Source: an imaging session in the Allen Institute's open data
# A motor cortex neuron makes up for a fading signal, then falls back

In this session a mouse earned water with the activity of one neuron in its motor cortex, and the task became harder by what looks like an accident. Over ten minutes the microscope image faded to half its brightness, while the fluorescence needed to bring the water stayed fixed. Each reward demanded more of the neuron than the last.

For seven minutes the water arrived as quickly as ever, and the neuron's activity at the start of each trial more than doubled. It did not burst more often. Its bursts came earlier, most dependably over a final run of eleven trials. Then the sustained response vanished and the mouse missed every remaining trial of the block. When the task resumed on much easier terms, the rewards came back but the strong response did not.

These are observations of one cell in one mouse. They suggest that the drive to a cortical neuron can be raised, retimed and withdrawn within minutes.

## The circuit and the task

Neurons in the upper layers of motor cortex combine input from the thalamus, from sensory and frontal cortex, and from one another. In natural movements, nobody can say exactly what one such cell contributes. A brain–computer interface settles the matter by wiring a chosen cell to the outcome. In other work on this task, mice raised the chosen neuron's activity within tens of trials, more than that of its neighbours (Daie and colleagues, 2026, preprint).

The mouse here was a female of nearly five months, imaged 125 µm deep in primary motor cortex. She carried the calcium indicator jRGECO1a under the Thy1 promoter, which labels mainly excitatory pyramidal neurons (Dana and colleagues, 2018). The cell type is nonetheless uncertain. The logged laser wavelength, 920 nm, is close to one at which this indicator barely reports activity (Dana and colleagues, 2016), and she had also received an injection of unrecorded content. Her earlier training is unknown.

The microscope followed 18 small spots and one larger, nearly inactive patch, about 19 times a second. The small spots covered roughly 2 to 24 square micrometres, so they may be dendrites, axons or parts of cell bodies. One spot controlled the task, and its source is called the controlling neuron here.

Each trial began with a water spout withdrawing and, 0.18 seconds later, a tone. Fluorescence above a threshold stepped the spout back towards the mouth, about a third of a second later. If the spout covered 6 mm within ten seconds, a lick released water. The next trial waited for the fluorescence to drop below threshold. Five minutes of rest came first, then a block of 51 completed trials, a break of five minutes, and a second block of 51. In the first block only, the software also scheduled one to three seconds of blue light after each trial; whether any reached the brain is unknown.

Activity below is the percentage by which fluorescence exceeded the cell's baseline, corrected for fading. A burst is an episode above 40% that peaks above 80%; single spikes were not resolved. A model of the rule that moved the spout matched whether it arrived on 101 of the 102 trials. It therefore estimates what a given stretch of activity would have earned under other conditions.

## At rest, the neuron was already active enough to win

Before the task began, the controlling neuron produced about nine bursts a minute, an approximate figure because a third of the resting frames were lost. A typical burst lasted one second and peaked at 109% above baseline. Bursts took up 18% of the time.

At the starting threshold, this resting activity would have delivered the spout on 89% of trials, in a median of 5.3 seconds. The mouse's real record over the first 14 trials was 14 rewards, in a median of 4.2 seconds. The neuron was somewhat livelier by then, at 13 bursts a minute, but its timing gave no detectable advantage over trials started at arbitrary moments.

Early success thus required no skill. It did supply what reinforcement needs: a frequent, naturally occurring event that is reliably followed by reward.

## The neuron's response grew as the demand rose

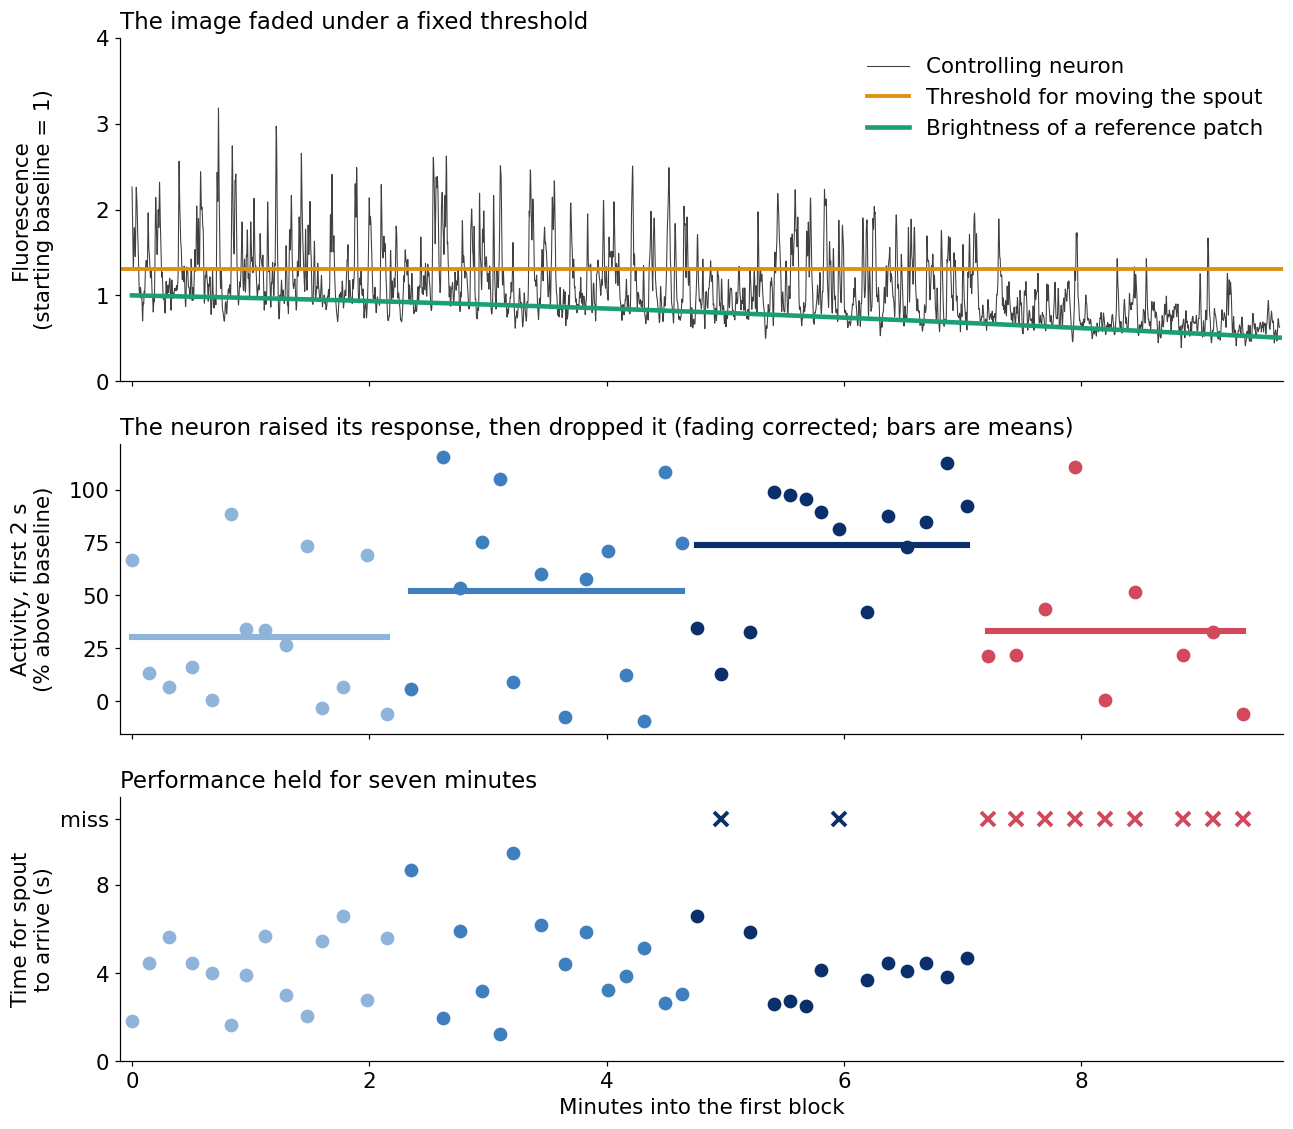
All 19 regions dimmed during the first block, to a median of 53% of their starting brightness. The controlling neuron's baseline fell in proportion to the inactive patch, so the loss was almost certainly optical. Brightness returned after the break by more than a modest rise in laser power could explain. A shrinking film of water under the objective is a plausible cause, though only a guess.

For the neuron, fading amounted to a rising threshold. On the first trial it had to exceed its baseline by 31% to move the spout. By trial 42 it needed 92%, and by the end of the block about 155%.

Its mean activity in the first two seconds after the tone was 30% in trials 1–14, 52% in trials 15–28 and 74% in trials 29–42 (rank correlation with trial number 0.47, p = 0.002). Activity between trials showed no trend. Across the same three stretches the spout took a median of 4.2, 4.1 and 4.3 seconds to arrive, and the mouse collected 40 of 42 rewards.

The rise was uneven. Through trial 31, strong and weak responses were mixed, averaging 40% with no detectable trend (correlation 0.12), and the task's generous margin absorbed much of the fading. The trend rests on trials 32–42, which averaged 87%.

By then the change mattered. At the brightness of trial 42, the activity of the first 14 trials would have succeeded about 18% of the time. That of trials 29–42 would have succeeded 71% of the time.

Tissue movement is an unlikely explanation. Measured movement accounted for about 12% of the variance in the neuron's signal, and the trend was intact without that share. The strong run also began before a lasting sideways shift of about 2 µm near trial 39. No other spot showed as clear a growth in its response to the tone, although four had weak upward trends.

The likely mechanism is reinforcement of whatever brain state made the neuron burst, or a return to a strategy learned earlier. Demand and practice increased together, and in other work this task raises activity even with a stable image. The session cannot show that the fading caused the rise.

## Bursts moved to the start of the trial

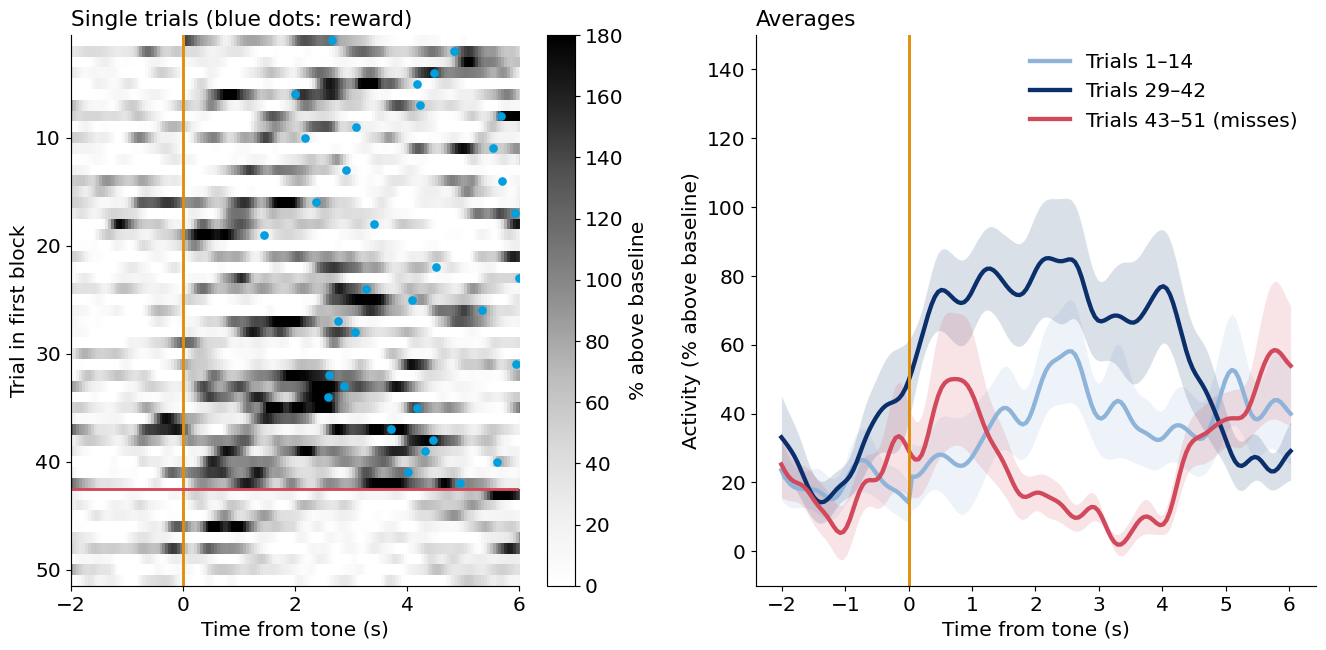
The neuron burst 13.2 times a minute in trials 1–14 and 13.1 times a minute in trials 29–42. The median peak went from 134% to 162%, and the median duration from 1.0 to 1.2 seconds, but neither difference was statistically reliable. The clear change was in timing. Early on, the neuron first reached burst level a median of 1.9 seconds after the tone. Late in the run it took 0.2 seconds. It got there within two seconds on 7 of the 14 early trials and 13 of the 14 late ones.

On four late trials a burst was already under way when the tone sounded. The withdrawing spout may have been the cue, or the circuit may have begun to anticipate the fairly regular start.

Timing now paid off. The late activity brought the spout in 4.2 seconds when trials began at the real tones, but would have needed 6.6 seconds had the tones been shifted in time (p = 0.02).

The neuron could produce a strong early response from the outset, and did so on a few of the first trials. What it gained was consistency. From trial 32, two trials after the first miss, it responded on eleven trials in a row. This pattern suggests that the start of a trial became better at recruiting an existing burst state. A general rise in excitability should also have raised activity between trials. Daie and colleagues found that learning this task changes local connections so as to route preparatory activity towards the controlling cell. That would fit, but so would stronger input from elsewhere, or a well-timed body movement.

## The sustained response collapsed within one trial

On trial 42 the neuron averaged 92% in the first two seconds. On trial 43 it averaged 21%, although the image had dimmed by only one more percentage point. Weak trials had occurred before, but now the mouse missed nine in a row, and the block was stopped during the tenth.

Brief bursts still sometimes followed the tone, and the first two seconds merely returned to their opening level. The sustained part of the response suffered most. Between two and four seconds after the tone, activity fell from 76% in trials 29–42 to 10% during the misses (p < 0.001), well below the 45% of the opening trials. Overall the neuron went back to about eight bursts a minute, peaking at 107%, almost exactly its resting behaviour.

Both the optics and the neuron contributed to the failure. At the original brightness, even this weakened activity would nearly always have succeeded. Had the neuron kept up its best performance, it would still have won about 44% of trials at the brightness reached midway through the misses.

Mice that must produce ever more motor cortex activity for a reward eventually reach a breaking point, which has been used as a measure of motivation (Zhang and colleagues, 2023). Something similar may have happened here. The brain's second-to-second movement halved during the misses, as if the animal had gone still, though the absence of drinking would contribute to that. One detail argues against simple discouragement: the drop came straight after six rewarded trials. A lapse of engagement may have come first and then persisted because ordinary bursts no longer paid. Alternatively, the approaching spout may itself have helped sustain the activity, a loop that broke once the spout stalled.

## Easy rewards did not bring the response back

The second block began with a brighter image and a lower threshold. For eleven trials the threshold lay about 7% below the neuron's baseline, and afterwards only about 23% above it. Measurement noise from a silent cell would have delivered the spout every time at the first setting, and probably often, though slowly, up to trial 32. Later the baseline sank a little and the spout needed eleven steps instead of nine, so real activity mattered again.

The mouse earned 45 of 51 rewards, and 14 of them came without any burst before the spout arrived. In the first block, every reward had been preceded by one.

The neuron averaged 31% in the two seconds after the tone, the same as at the start of the day, and showed no upward trend. It burst only seven or eight times a minute, but the bursts were as large as in the opening trials (median peak 132%), so the signal was still readable. Activity still rose a little after the tone, but too little to bring the spout sooner than arbitrary timing would have.

The strong response stayed away even over the last 19 trials, when the spout's median journey lengthened from 2.7 to 6.2 seconds. Most of these trials still paid, so the demand may have been too mild. The mouse was probably also losing its thirst. Licks in the 2.5 seconds after a reward fell from 12 at the start of the session to 6 at the end. On four late trials, including the last three, the spout arrived and the mouse left it untouched. Demand, motivation and the end of the blue-light schedule cannot be separated here.

## A second spot carried nearly the same signal

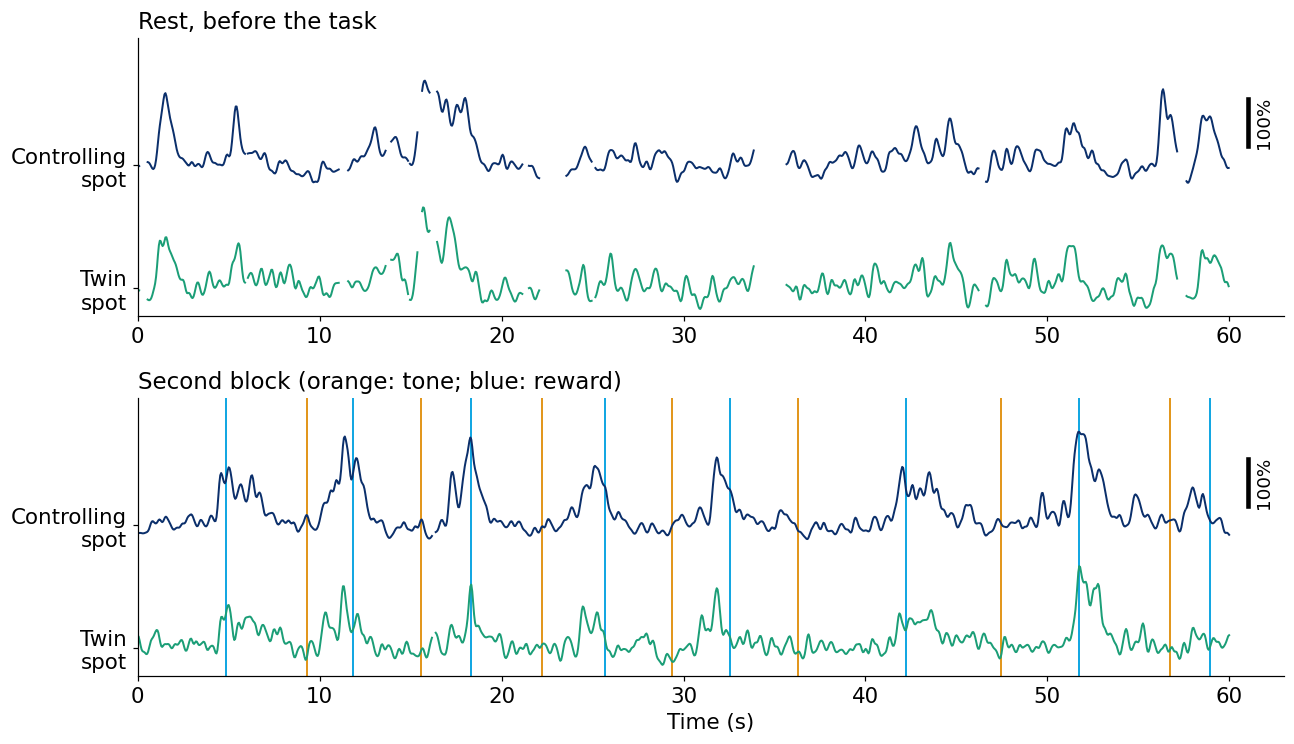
One other spot mirrored the controlling one throughout the day. Their correlation was 0.74 at rest and 0.74 to 0.82 in the task, or 0.90 to 0.97 after allowing for measurement noise. This twin joined 107 of 111 large bursts, those peaking above 120%, and its fluctuations were about 60 to 80% as large. At rest their frame-to-frame noise was almost independent (correlation 0.05), so they were not the same piece of image counted twice.

No other spot came close, the best correlation at rest being 0.15. The two are probably parts of one neuron. In visual cortex, calcium events are likewise shared widely across the dendrites and cell body of a single pyramidal cell (Francioni and colleagues, 2019).

The twin had no influence on the spout, yet its activity after the tone also rose in the first block, from 19% to 45%, and fell to 16% during the misses. Its trend was weaker, and not significant, when measured against the level just before each trial. The bursts therefore extended beyond the monitored spot. Whether they filled the whole cell is unknown, since the two spots could lie on one short branch.

## The build-up to reward came from the task's own rule

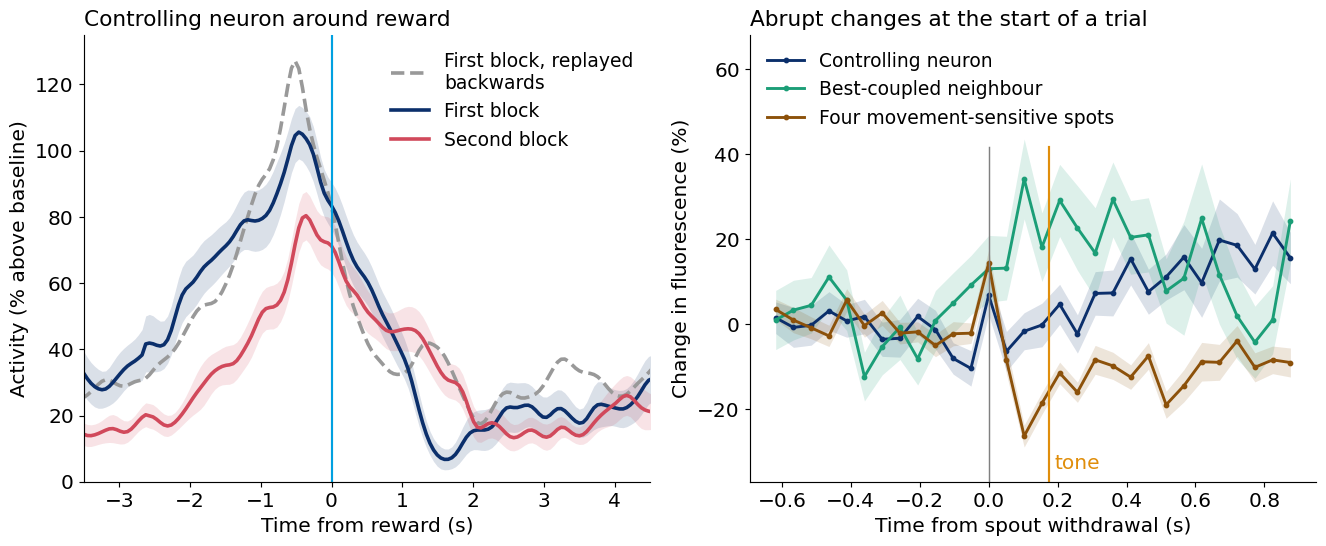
Averaged around reward, the neuron appears to ramp up for two seconds and peak half a second before the water. This resembles anticipation, but bursts cause rewards here, so any bursting cell would show it. The same activity played backwards through the task's rule gives a build-up at least as large: 105% in the last second, against the real 93%.

The link to licking was loose. Across 37 licking bouts between trials of the first block, the signal rose from 8% in the second before onset to 38% in the second after, but reached burst level in only 11. The twin barely followed, so part of this rise may be tissue movement.

After reward in the first block, the neuron fell almost silent. It averaged 12% between 1.2 and 2.2 seconds after the water, where the rule alone predicts 31%. In the second block it was still at 30% then, and reached a similar low (16%) a second later. Drinking may withdraw its drive or recruit inhibition, but it also moves the tissue.

The blue light is another suspect, because it was scheduled to start just where the earlier trough begins. However, the inactive patch showed no flash, and the neuron did not react to the command on missed trials. The cause of the trough remains open.

## Neighbours were weakly coupled, and some responses were probably movement

Eight spots besides the controlling neuron and its twin changed reliably around reward in both blocks. At face value they form a sequence. Two were active in the second before reward, one peaked about a quarter of a second after it, and others peaked during drinking, up to about two seconds later.

Much of this is suspect. Four of the late spots dimmed together within a tenth of a second of the spout withdrawing, by 26% in the first block and 15% in the second. That is faster than the controlling neuron's bursts decayed, and looks like a jolt or flinch moving small structures out of focus. One of them brightened to 46% above baseline during drinking, but also lost 47% of its brightness during an apparent focus change in the second block. Small structures are known to be vulnerable to such artefacts (Ryan and colleagues, 2020). The controlling neuron showed no comparable step at withdrawal.

The two spots active before reward are better candidates for partners, although both jumped abruptly at spout withdrawal in the first block. One had a correlation with the controlling neuron of 0.07 at rest, 0.33 in the first block and 0.14 in the second. Much of that went with shared task events and movement; what remained was 0.16 and 0.04. The other kept a weak coupling throughout, from 0.15 at rest to 0.24 in the task. Neither reliably led the controlling neuron. Common task-related input or shared movement is the simplest account, and no spot in this small sample looks like the source of the bursts.

## What remains open

The neuron's bursts went with small brain movements during the task (correlations up to 0.38), and more weakly at rest (up to 0.2). Drinking explains at least part of this, but the mouse may also have found a posture or movement that engaged the cell. No video, pupil or running record exists to check this or to measure arousal.

The session does show that a steady success rate can conceal a large adjustment in a single neuron, and that the adjustment can disappear from one trial to the next. That speed favours a flexible input that the animal switches on and off. Whether lasting synaptic changes helped to aim that input at this cell is beyond what these recordings can tell.

